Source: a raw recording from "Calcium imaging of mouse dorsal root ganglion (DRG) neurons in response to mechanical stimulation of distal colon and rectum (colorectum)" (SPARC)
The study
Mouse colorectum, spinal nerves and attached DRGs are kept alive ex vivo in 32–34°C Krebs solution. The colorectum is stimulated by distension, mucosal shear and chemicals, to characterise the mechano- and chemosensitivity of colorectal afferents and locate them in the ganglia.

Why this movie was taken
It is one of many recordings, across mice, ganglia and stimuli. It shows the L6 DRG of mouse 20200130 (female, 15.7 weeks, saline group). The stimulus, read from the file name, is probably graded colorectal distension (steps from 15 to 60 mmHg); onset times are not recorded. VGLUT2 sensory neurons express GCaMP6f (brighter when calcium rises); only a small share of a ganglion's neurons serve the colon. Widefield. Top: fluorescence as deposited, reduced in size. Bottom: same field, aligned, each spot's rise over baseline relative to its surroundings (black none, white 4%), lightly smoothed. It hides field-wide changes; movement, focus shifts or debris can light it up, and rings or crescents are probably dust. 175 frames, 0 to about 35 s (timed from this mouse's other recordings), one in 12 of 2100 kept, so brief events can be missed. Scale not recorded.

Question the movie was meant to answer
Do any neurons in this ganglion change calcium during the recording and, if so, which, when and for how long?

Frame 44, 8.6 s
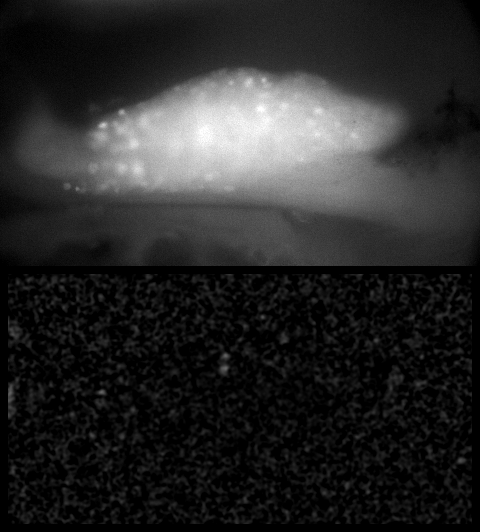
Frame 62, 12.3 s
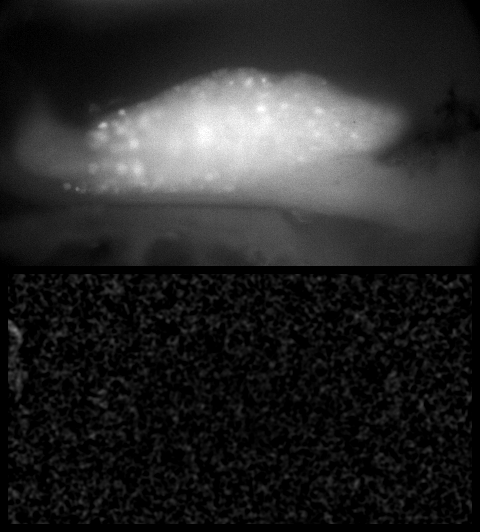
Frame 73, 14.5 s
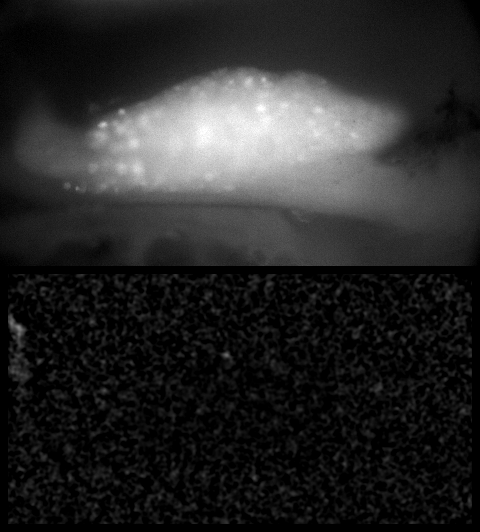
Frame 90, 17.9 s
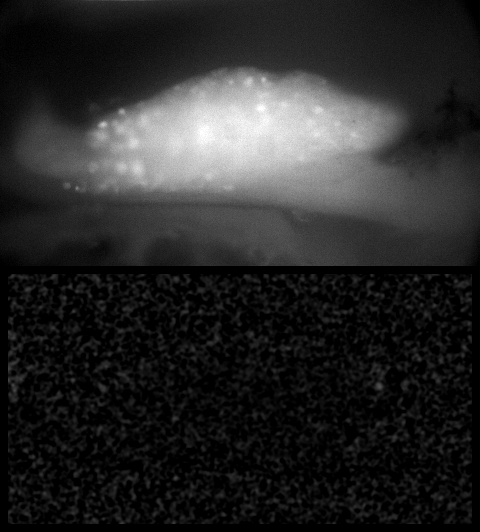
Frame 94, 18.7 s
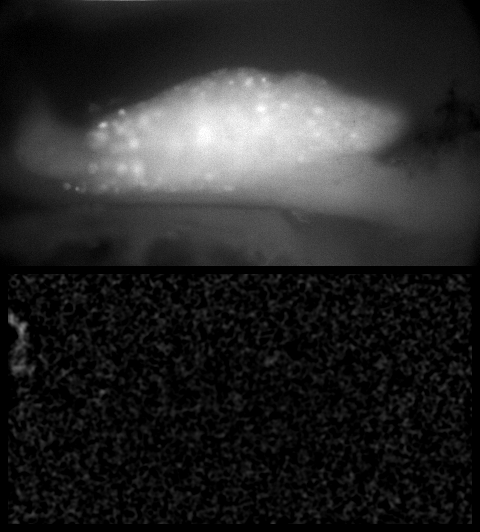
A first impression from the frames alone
One neuron answers four successive tissue displacements with growing, probably graded calcium responses. Seen: the same compact spot brightens in all four displacements. It reaches about 2% in the first two and the map's 4% ceiling in the third and fourth; the raw rise was noted at 7-10% in the third and about 13% in the fourth. No sharp bright soma does this, and the signal dips and recovers while the tissue stays displaced, so movement explains it poorly. Inference: if the displacements are rising distension steps, this afferent encodes intensity from the lowest step upward. The jump between the second and third steps is steep. A true change in firing, GCaMP6f's non-linear response to calcium, or sensitisation by repeated stretch could each produce it. Calcium left at about 0.6% before the fourth step may also have added to that response.

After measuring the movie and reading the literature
Gut nerve cell's graded stretch response not repeated
One sensory nerve cell brightened in all four probable gut inflations, much more in the last two than the first two, but in the one other recording where what is probably the same cell could be measured, it answered all four about equally.

Against the claim first. The growth of the response did not repeat in the one other distension recording where this cell could probably be measured, and the decisive tests (pressure record, shuffled or equal steps, all 2100 frames) cannot be run here. Everything below concerns one cell in one ganglion.

The brightening itself is real. A soma barely visible at rest becomes a compact bright spot in four of four tissue displacements, with peaks of 3.4, 3.8, 9.0 and 11.3%. Of 26,970 ganglion pixels, only the 19 at this spot rise by over 1% in all four steps. Locking to the steps exceeds time-shifted controls (p = 0.011). Sharp neighbours dim or stay flat, the signal dips and recovers within step 3, and in a same-plane shear movie with about 4 px displacement the spot stays at noise. A focus change in steps 3-4 may still distort amplitude.

'Growing' is better called two small responses and two large ones: net peaks 4.1, 3.7, 8.9 and 9.9%. The jump holds for every disc and centre tried (late-to-early ratio 1.87-2.64). It is in the raw panel, so the clipped and smoothed map did not create it.

In lyr1_2, five landmark somata place the cell within about 2 px, and displacement is similar. The cell is already active before step 1. It rises in four of four steps, though the step locking is statistically weaker (p = 0.11 for the mean, 0.023 for the weakest step), and the ratio is 0.89 (0.83-1.02). In lyr3_2 nothing is seen, but the cell has no contrast there. Other responding cells give mixed profiles. So distension sensitivity is likely, and stable intensity coding by this cell is not supported. If the lyr1_2 spot is a different neuron (about 20%), the grading is merely untested.

Cause is untested. Spike number, indicator summation, sensitisation and masking by ongoing firing all remain. The source group reports over 3% per spike, so the early steps may be one or a few spikes; that is inference, since 11 of 12 frames are missing.

A change of state is the most novel reading: silent at rest in both lyr0 movies, active in both lyr1 movies, with one rise at shear onset. Unknown order and cell identity keep it at 15%.

Responding to all four pressures defines low-threshold muscular afferents in the source paper, about a third of L6 colorectal cells in PMC6513768. Graded firing with distension is established. The observation is ordinary; what is left is a caution against reading intensity coding from a single rising ramp.

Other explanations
1) Movement or focus artefact, about 3-5%. Against: neighbours dim or stay flat, the step-3 dip, and the flat trace in lyr0_3. For: focus changes in steps 3-4, when the signal is largest, so amplitude distortion of a few percent is not excluded.
2) Sensitisation by repeated stretch, about 15%. For: pressure and order are confounded, and lyr1 activity differs. Against: step 2 is not above step 1; no growth within lyr1_2.
3) Residual calcium: explains much of the small step 3-to-4 rise in peak, not the step 2-to-3 jump.
4) Indicator non-linearity or summation, a contributor, about 50%; untested. The source group reports over 3% per spike and summation above 0.5 Hz.
5) The lyr1_2 spot is another neuron at another depth, about 20%. Five landmarks predict A within about 2 px (fit residual up to 1.4 px), partner B within about 3 px. If so, the grading is untested rather than unrepeated.
6) Weak steps 1-2 are chance spontaneous events, about 10%. B is active from before step 1 to about 11 s, and the matched A is spontaneously active in lyr1.
7) Saturation, or ongoing firing masking grading in lyr1_2, about 20%; untested. Its absolute peaks (6-7%) stay below the 11% of the main movie, but baselines differ.

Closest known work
Nearest, opened in part: PMC6513768. Same preparation and stimulus; 791 afferents, 34% of L6 cells LT-muscular; Fig 3B caption describes GCaMP6f responses to graded distension. It says dF/F magnitude varies between neurons for the same activity and prefers counting transients, and that threshold stimuli evoke few spikes. Differs: no passage read compares repeated ramps in one neuron.
PMC7991386, opened: same preparation and class definitions.
PMC6288476, opened in part (review): muscular afferents with low thresholds and wide dynamic range; L6 'high frequency' cells with steep distension-response profiles. Graded firing is thus already known.
PMC13254814, search result only: bladder afferent classes.
Left as new: only the failure of grading to repeat in one probable cell, which is a caution rather than a discovery.

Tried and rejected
- Movement: tested with neighbour somata, all ganglion pixels and lyr0_3; rejected as the cause, not as a distortion of amplitude.
- Stable intensity coding: tested on a second ramp; did not repeat, whatever the disc or centre.
- Could processing produce it? The bottom map's 4% ceiling, smoothing and local subtraction compress steps 3-4 (map about 3-3.5% in the disc), so they cannot create the jump, which is in the top panel. Widefield light from other depths dilutes dF/F. Keeping 1 frame in 12 hides single spikes. The depositors' alignment and resizing could alter amplitudes slightly, but 18 of 18 of my disc and centre families kept the jump: the ratio never fell below 1.87.
- Whole-image registration between layers failed (error about 0.95); landmark somata were used instead.
- Residual shift alone is not a displacement measure: it wraps because the file is already aligned.
- lyr3_2 is not a true negative for A: contrast 0% there, while C responds in its late steps (6.6, 5.2%), so the measurement works.
- Grading in other cells is mixed: C net peaks 0.6, 3.3, 2.5, 4.3% (main), 1.9, 0.3, 1.8, 2.8% (lyr1_2); the (342,54) cell 1.1, 3.5, 8.3, 3.7% (lyr1_2). No population claim is made.

